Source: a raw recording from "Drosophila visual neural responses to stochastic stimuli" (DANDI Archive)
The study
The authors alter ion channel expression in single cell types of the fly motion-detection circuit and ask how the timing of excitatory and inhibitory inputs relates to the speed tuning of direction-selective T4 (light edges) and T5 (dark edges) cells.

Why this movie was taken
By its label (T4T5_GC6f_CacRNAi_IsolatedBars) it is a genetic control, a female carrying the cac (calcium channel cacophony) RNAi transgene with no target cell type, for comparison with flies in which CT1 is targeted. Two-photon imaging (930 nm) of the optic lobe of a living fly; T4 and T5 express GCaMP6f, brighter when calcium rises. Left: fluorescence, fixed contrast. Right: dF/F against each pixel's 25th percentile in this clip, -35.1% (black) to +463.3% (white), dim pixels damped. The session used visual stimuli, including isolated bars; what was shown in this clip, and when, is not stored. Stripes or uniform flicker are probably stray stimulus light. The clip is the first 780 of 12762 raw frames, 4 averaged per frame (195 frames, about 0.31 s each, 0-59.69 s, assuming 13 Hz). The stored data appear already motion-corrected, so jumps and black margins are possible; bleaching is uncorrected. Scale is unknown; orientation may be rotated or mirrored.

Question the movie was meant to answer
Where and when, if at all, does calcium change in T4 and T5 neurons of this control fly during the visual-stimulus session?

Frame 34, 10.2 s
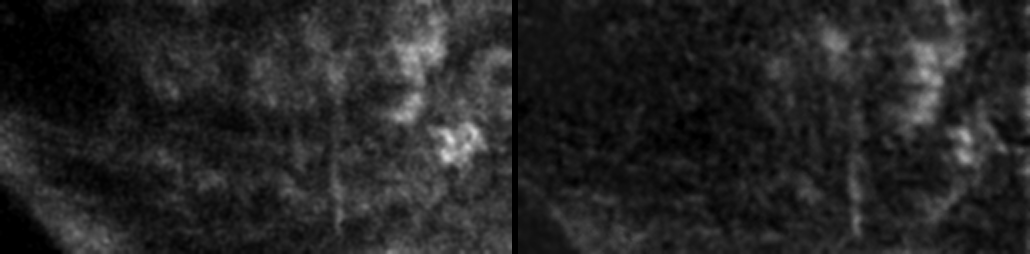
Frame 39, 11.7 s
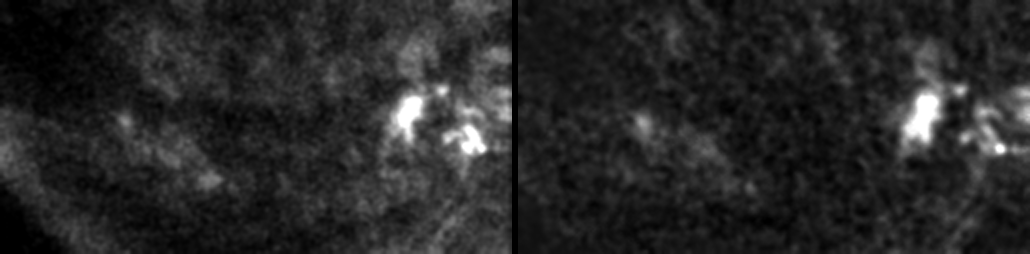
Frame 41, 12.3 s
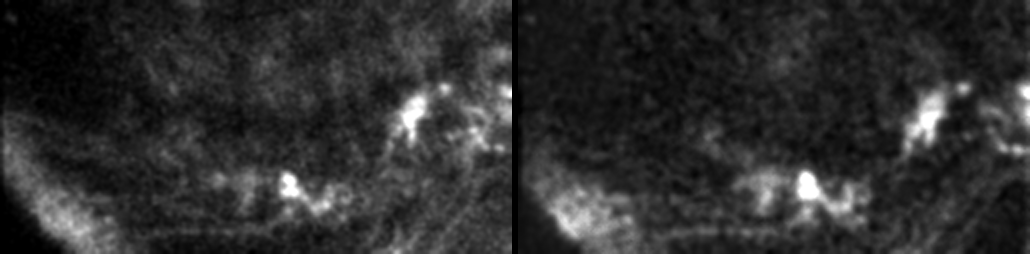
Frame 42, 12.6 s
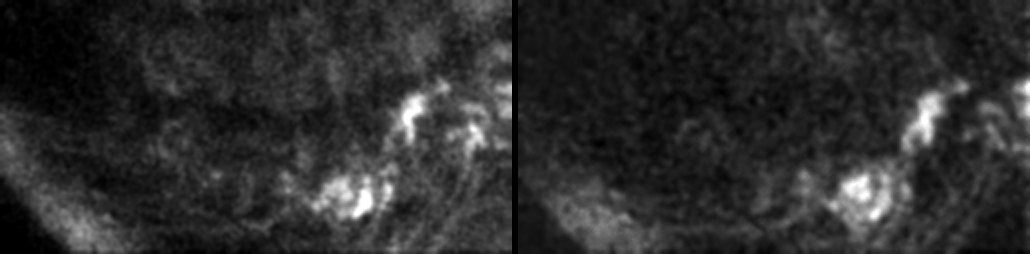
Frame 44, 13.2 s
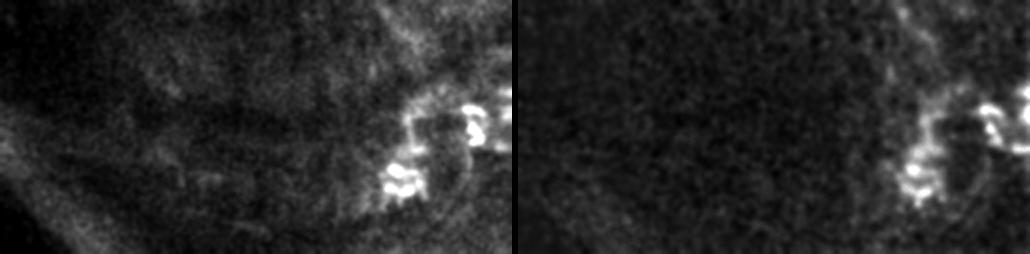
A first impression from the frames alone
The response may repeat every ~49 s, with sweep direction alternating within a ~24.5 s opener cycle. Seen: the same thin process and band positions open the responses at 8.6, 33.5 and 57.5 s, but what follows differs. At 10.2 s an upper patch near the edge of the imaged area and a two-cored lower arbor beneath it are lit. At 59.1 s, 49 s later, an upper group and a two-cored lower arbor are lit at nearly the same positions. At 34.5-34.8 s that lower arbor is almost silent; the looped arbor at the edge leads and activity then runs the other way. Inference: the first and third openers share one stimulus direction and the middle opener has the other. The notes treat the openers as equivalent. This predicts a wave running like the first one at about 61 s, just after the clip ends.

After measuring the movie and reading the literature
Fly motion cells follow a shared stimulus script
In six one-minute recordings, calcium in motion-sensing fly cells sweeps one way twice and then the other way twice at nearly the same times, and the activity at the end looks most like that of 49 seconds earlier, as expected if all were shown the same scripted moving patterns.

Two tests the claim needs cannot be run: looking for a first-type sweep near 61 s, and checking the period over the full recording. Every clip ends at 59.7 s. A true loop is therefore unproven.

T4 and T5 cells report the direction of visual motion, and neighbouring cells view neighbouring parts of the scene. A pattern crossing the screen should light the tissue in sequence, and one moving back should reverse that sequence. The first reader proposed that responses in this control fly repeat after about 49 s, with direction switching halfway.

What is seen supports the pattern. In the main clip, lower-band activity runs one way at about 12 and 25 s and the other way at about 35 and 48 s; across six recordings this holds in 22 of 24 sweeps, with one tie and one slightly opposite. A forward-versus-reversed comparison agrees for sweeps 1-2 (5 of 6), 3-4 (6 of 6) and 1-3 (6 of 6), but is inconclusive for the other pairs (4, 4 and 2 of 6). The third opener matches activity 49 s earlier better than at any other lag in 6 of 6 recordings, also when each pixel is normalised (6 of 6, narrowly in rec_15982966). In the bootstrap and last-five-frames versions it is 5 of 6, with rec_15982966 the exception each time.

Some details of the first description fail. The two-cored lower arbor is not shown to be nearly silent at 34.5-34.8 s (1.75 and 2.05 times its early level), although a looped neighbour supplies much of that light. It is also bright near 23 s, so it does not mark an opener. A bright edge arbor is strong in the first opener and still weak when the clip ends.

All six recordings, from three genotype labels, share this timing (trace correlations 0.72-0.90), although estimated onsets differ by up to 1.6 s. An internal rhythm locked to the start of each recording is implausible; a shared stimulus schedule is the best explanation. Drift is below 2 px and no frames repeat. Averaging and display scaling could blur but not create this.

The stimulus is inferred. Moving edges used to sort T4 from T5 are likely: another lab always began T4/T5 recordings with ON and OFF edges in four directions, and the source lab sorted cells by light and dark edges. The record gives no timing, and the source paper could not be opened. A list that does not loop but begins again similarly remains possible. The finding is ordinary: a mostly correct reading of the protocol, useful for aligning clips without a stimulus log.

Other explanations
(a) Openers equivalent, period 24.5 s, differences only trial variability: 49 s beats 24.5 s in 6 of 6, and sweep signs reverse (22 of 24 windows); about 4%. (b) Ordered but non-looping list whose third opener only resembles the first (for example another speed or polarity): not excluded, clips too short; about 25% and the main rival to a loop. (c) Intrinsic slow rhythm or travelling wave: six recordings share timing to about a second from recording onset; under 2%. (d) Drift, stray light, spliced frames: under 2%. (e) A few arbors that answer many stimuli: explains the 36.6 s match in the main clip and the 21.2 s tie in rec_15982966, but 49 s survives pixel z-scoring in 6 of 6, though narrowly in rec_15982966 (0.28 against 0.25 at 14.8 s); under 3%.

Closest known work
Nearest: PMC13211874 (opened). Same: T4/T5 recordings always started with ON and OFF edges moving in four directions, for ROI selection. Differs: another lab, 20 deg/s edges, no 49 s cycle in the passages read. PMC10522332 (opened): 930 nm, 6-13 Hz imaging with ROIs sorted T4 or T5 by light versus dark edges; passages read give no order or timing. PMC7069908 (opened): review of T4/T5 ON/OFF direction selectivity. PMC5047565 (opened): gratings in different directions light different lobula plate regions; no timed sweep. PMC10673857 (opened): randomized stimuli, so a fixed order is a protocol choice. Left as new: only the particular stimulus order and about 49 s recurrence read from these clips, a fact about the protocol.

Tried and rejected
Pixel peak-time regression: wrong sign for sweep 2 in rec_15982359 (r_x -0.62) and rec_15982966 (-0.26), and weak elsewhere (main sweep 4 -0.21; rec_15982397 sweep 3 -0.06); other active arbors contaminate it, so a kymograph line fit with quiet-window nulls was used. Whole-field autocorrelation: peaks near 24 s in five of six, nothing at 49 s testable in 60 s, and blind to place and direction. A box over looped plus lobed arbors did not separate openers; smaller boxes did so only partly.
PROCESSING. The maps come from the fluorescence panel (fixed contrast), not the dF/F panel, so the clip-percentile baseline cannot create them; a rolling 20th-percentile baseline was subtracted by me. Averaging four raw frames (0.31 s) and 1 px smoothing blur sweeps but cannot create a 49 s lag or reversed order. The imaged plane is a single section, so cells leaving focus could alter local intensity, but not with common timing in six recordings. The excerpt (first 780 of 12,762 frames) does limit the claim: one partial recurrence.

